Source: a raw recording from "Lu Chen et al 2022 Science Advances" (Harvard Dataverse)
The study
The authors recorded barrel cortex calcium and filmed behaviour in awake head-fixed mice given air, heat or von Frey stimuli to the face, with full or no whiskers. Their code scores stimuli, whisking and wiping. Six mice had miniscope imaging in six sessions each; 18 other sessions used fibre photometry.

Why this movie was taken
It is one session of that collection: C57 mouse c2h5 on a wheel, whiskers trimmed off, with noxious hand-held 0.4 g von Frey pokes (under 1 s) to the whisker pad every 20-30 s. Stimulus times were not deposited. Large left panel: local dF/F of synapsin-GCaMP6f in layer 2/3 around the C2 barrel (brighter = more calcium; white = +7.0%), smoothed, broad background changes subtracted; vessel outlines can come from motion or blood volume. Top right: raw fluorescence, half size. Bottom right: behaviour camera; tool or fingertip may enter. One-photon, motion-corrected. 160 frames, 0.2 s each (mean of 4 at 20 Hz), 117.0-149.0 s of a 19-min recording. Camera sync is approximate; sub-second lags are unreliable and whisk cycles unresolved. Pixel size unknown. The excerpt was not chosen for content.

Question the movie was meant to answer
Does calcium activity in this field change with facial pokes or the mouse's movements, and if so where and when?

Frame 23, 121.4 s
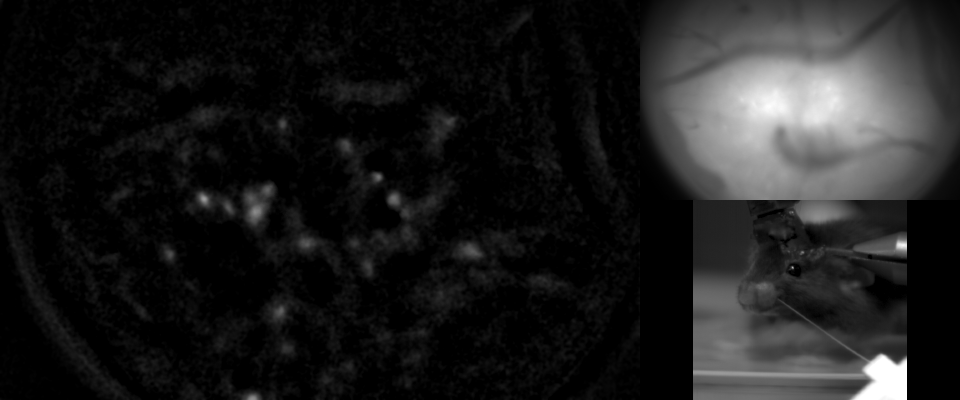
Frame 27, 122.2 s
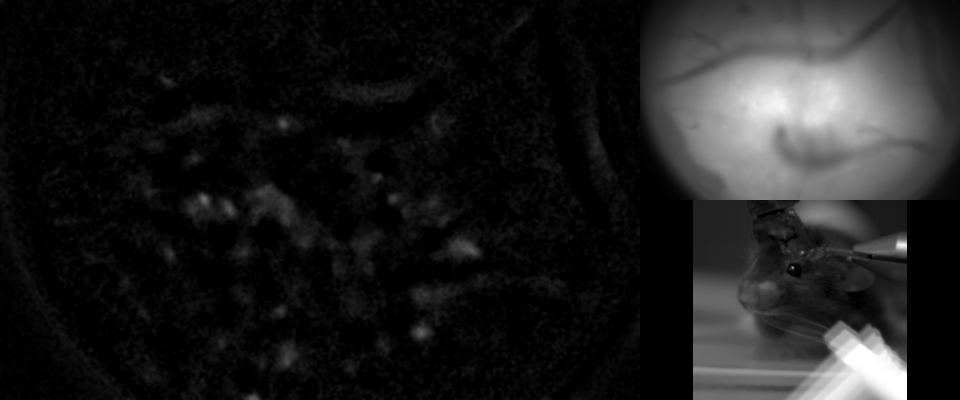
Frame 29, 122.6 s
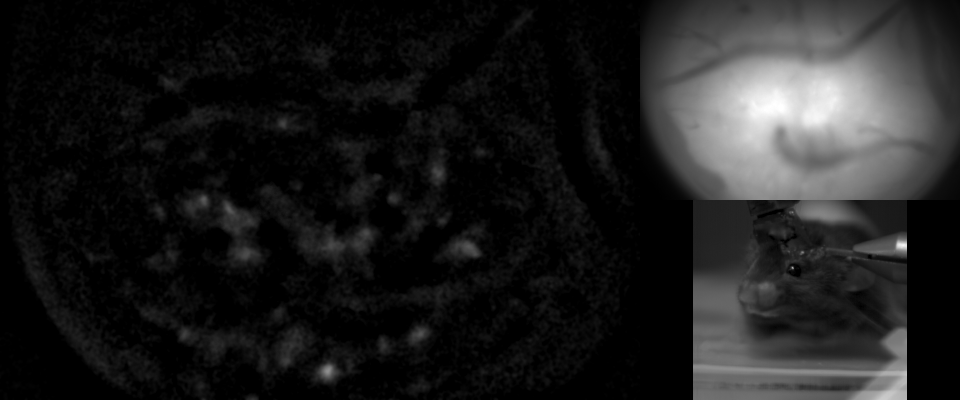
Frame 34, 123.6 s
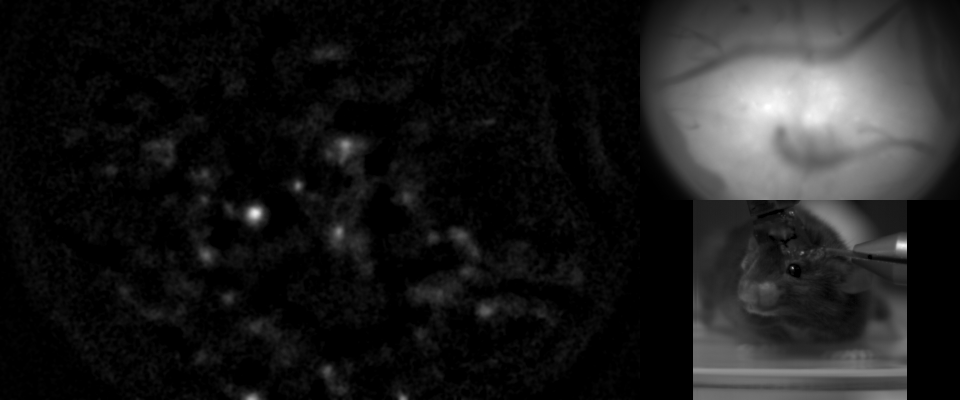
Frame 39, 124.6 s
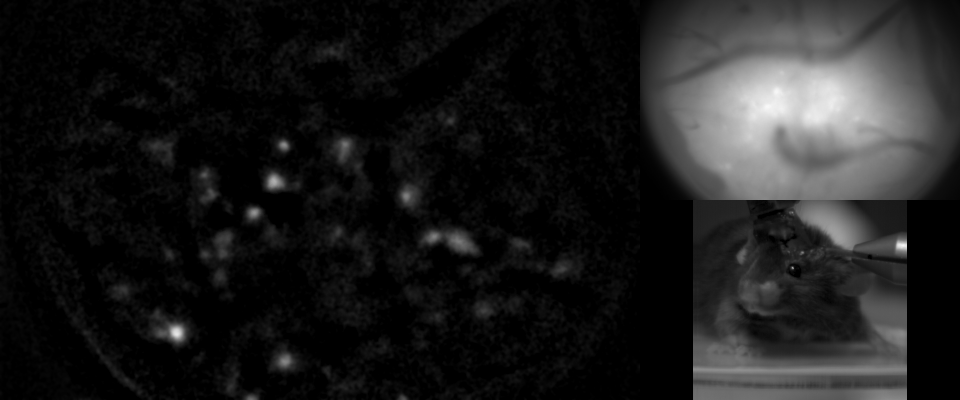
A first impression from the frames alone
Brief field-wide fluorescence rise after both visible filament loads, almost hidden in local dF/F. Seen: the filament bows at 122.2 s and again at 141.6 s. Each time raw fluorescence then rises across the whole field, by about 9% and 4-5% in the earlier measurements. It peaks 0.6-0.8 s later and is mostly gone within about another second. These are the two largest rises in the excerpt, and movement onsets without loading gave at most about 2.6%. Established: one-photon background carries neuropil and out-of-focus calcium, and GCaMP6f can follow a decay this fast. Inference: noxious or touch input to trimmed-whisker barrel cortex may be carried mainly by shared neuropil, which a cell-extraction pipeline would discard. Two pokes during movement cannot separate touch, pain, startle and boosted running.

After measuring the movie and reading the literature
Whole imaged cortex brightens briefly after face pokes
After 7 of 8 visible filament pokes to the face, in three mice, calcium-sensor light across the imaged patch of touch cortex rose by 2.6 to 8.8 percent, usually briefly, but the clips cannot tell touch, pain and the mouse's own flinch apart.

What cannot be tested comes first: no calcium-insensitive channel, exact stimulus times, innocuous touch or long movement-matched sham is available. The cause of the signal is therefore open.

What is seen is a rise after 7 of 8 visible filament loads, in four movies from three mice. In this trimmed-whisker mouse the filament bows at frames 27-28 and 123-125. The unsubtracted field then swells by 8.8% at frame 30 and 4.4% at frame 127, each gone about a second later. Both exceed every sham window, the second narrowly. A 3.4% rise at frame 51, while the animal is almost still, shows that event 2 is not far from spontaneous change.

The signal behaves like indicator light from tissue. It is roughly proportional to brightness, covers vessels and parenchyma, and carries patches that differ between the two pokes. Handle light, lateral motion and frame averaging do not explain it; axial motion cannot be fully excluded.

Elsewhere, five of six loads rose by 2.65-8.3%, four with sham fraction below 0.04. Without the discovery movie the loads still exceed shifted controls (mean z 2.0, p 0.0009), although bends were marked by eye. Contrary results: one full-whisker load was at sham level and the other was a one-frame spike that may be motion; one c2h6 load dipped and then peaked late; c2h4 stayed bright for seconds. The c2h2 movies show no bend, and their flinches gave no consistent rise.

Movement remains entangled. In c2h6, contact-free movements as large as those at the loads gave almost nothing, which favours touch or pain input. Event 1 and the c2h4 loads had stronger jerks than any sham, and other contact-free jumps reached 2.6-4.5%.

The rise is hidden in local dF/F largely because that panel subtracts broad change. Separable bright spots were not recruited above sham for either poke here, a weak hint of a neuropil-dominated response, tested in one movie only.

The nearest opened paper, PMC9243138, already reports layer 5b barrel and dysgranular spiking peaking when a pad filament bends; facial-puff population responses (PMC8632658) and run-onset activation (PMC6565743) also make a bulk rise expected. The source paper could not be opened, and its photometry may already show it. I read this as a real, ordinary bulk sensory-plus-flinch response.

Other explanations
Flinch, startle or boosted running as main driver: about 40%. For: loads coincide with body or face movement; event 1 (jump 7.9 against 4.5) and c2h4's loads (trimmed 9.6 and 11.5 against 2.0; full 9.8 and 6.0 against 4.7) have no movement match; some contact-free jumps gave 2.6-4.5%. Against: the c2h6 and event 2 comparisons above, and main f91 (4.3, 1.2%) and f57 (4.3, -0.7%). The movement score is crude and includes tool pixels.
Axial motion or focus: about 10% for the main movie. Against: shifts at most 0.08 px, vessel contrast 0.0527-0.0532 over event 1, similar rise over vessels. Axial motion is not directly measurable. More plausible for full-whisker c2h4 f23, with vessel-edge negatives.
Stray light from the white handle: below 5%. Handle is large at f27-28 when the field is -1.0 to +0.6%; the rise is proportional and patchy. Approximate sync weakens the timing part.
Blood volume: below 5% for the fast rise; may explain later dark vessels at f132-134.
Chance spontaneous synchrony: about 5% for event 1, about 15% for event 2, given the 3.4% rise at f51 in stillness.

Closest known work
NEAREST: PMC9243138 (opened, passages): von Frey (10 g, whiskers removed) on the whisker pad raises multiunit activity in layer 5b of barrel and dysgranular cortex, maximal when the filament bends; noxious heat on a head-fixed treadmill drives escape running. Same: bend-timed response to pad von Frey in S1. Left as new: bulk one-photon layer 2/3 signal at 0.4 g in awake mice, only as a new case.
PMC8632658 (opened, passages): awake barrel cortex, air puff to vibrissae and cheek evokes average population signals, rest and running separated. Differs: voltage dye and two-photon calcium, air puff.
PMC6565743 (opened, passages): running with whisking raises layer 2/3 and 5 activity without touch; about a third of neurons rise at run onset, lasting seconds. Same: movement confound. Differs: cells only, no pokes.
PMC9452502 (opened, passages): wide-field GCaMP6s shows fast S1-S2-insula responses to tooth-ligament stimulation. Differs: anaesthetised, other site.
PMC9205633 (opened, passages): describes MIN1PIPE-style morphological background removal. Explains why such a rise is discarded; methods only.
PMC10731520 (opened, passages): whisker contact between mice and global wide-field signals, haemodynamic correction. Differs: social contact.
PMC8788860 (opened, passages): C2 barrel cell responses to whisker deflection, neuropil-ring subtraction. Differs: two-photon cells, trained task.

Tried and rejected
Handle-light veil, rigid motion, duplicate frames and saturation rejected. Automatic tool-pixel timing failed in the c2h2 movies, so those were scored by eye on flinch or eye closure only. An automatic patch-maximum search hit an image-edge NaN in a check and was redone in a check. Camera background brightness was not informative. The 13-20% rises in the faintest tissue (under 10 grey levels) are treated as display-offset effects. My earlier statement that no load has a movement match was too broad: it holds for event 1 and c2h4, not for event 2 or c2h6.

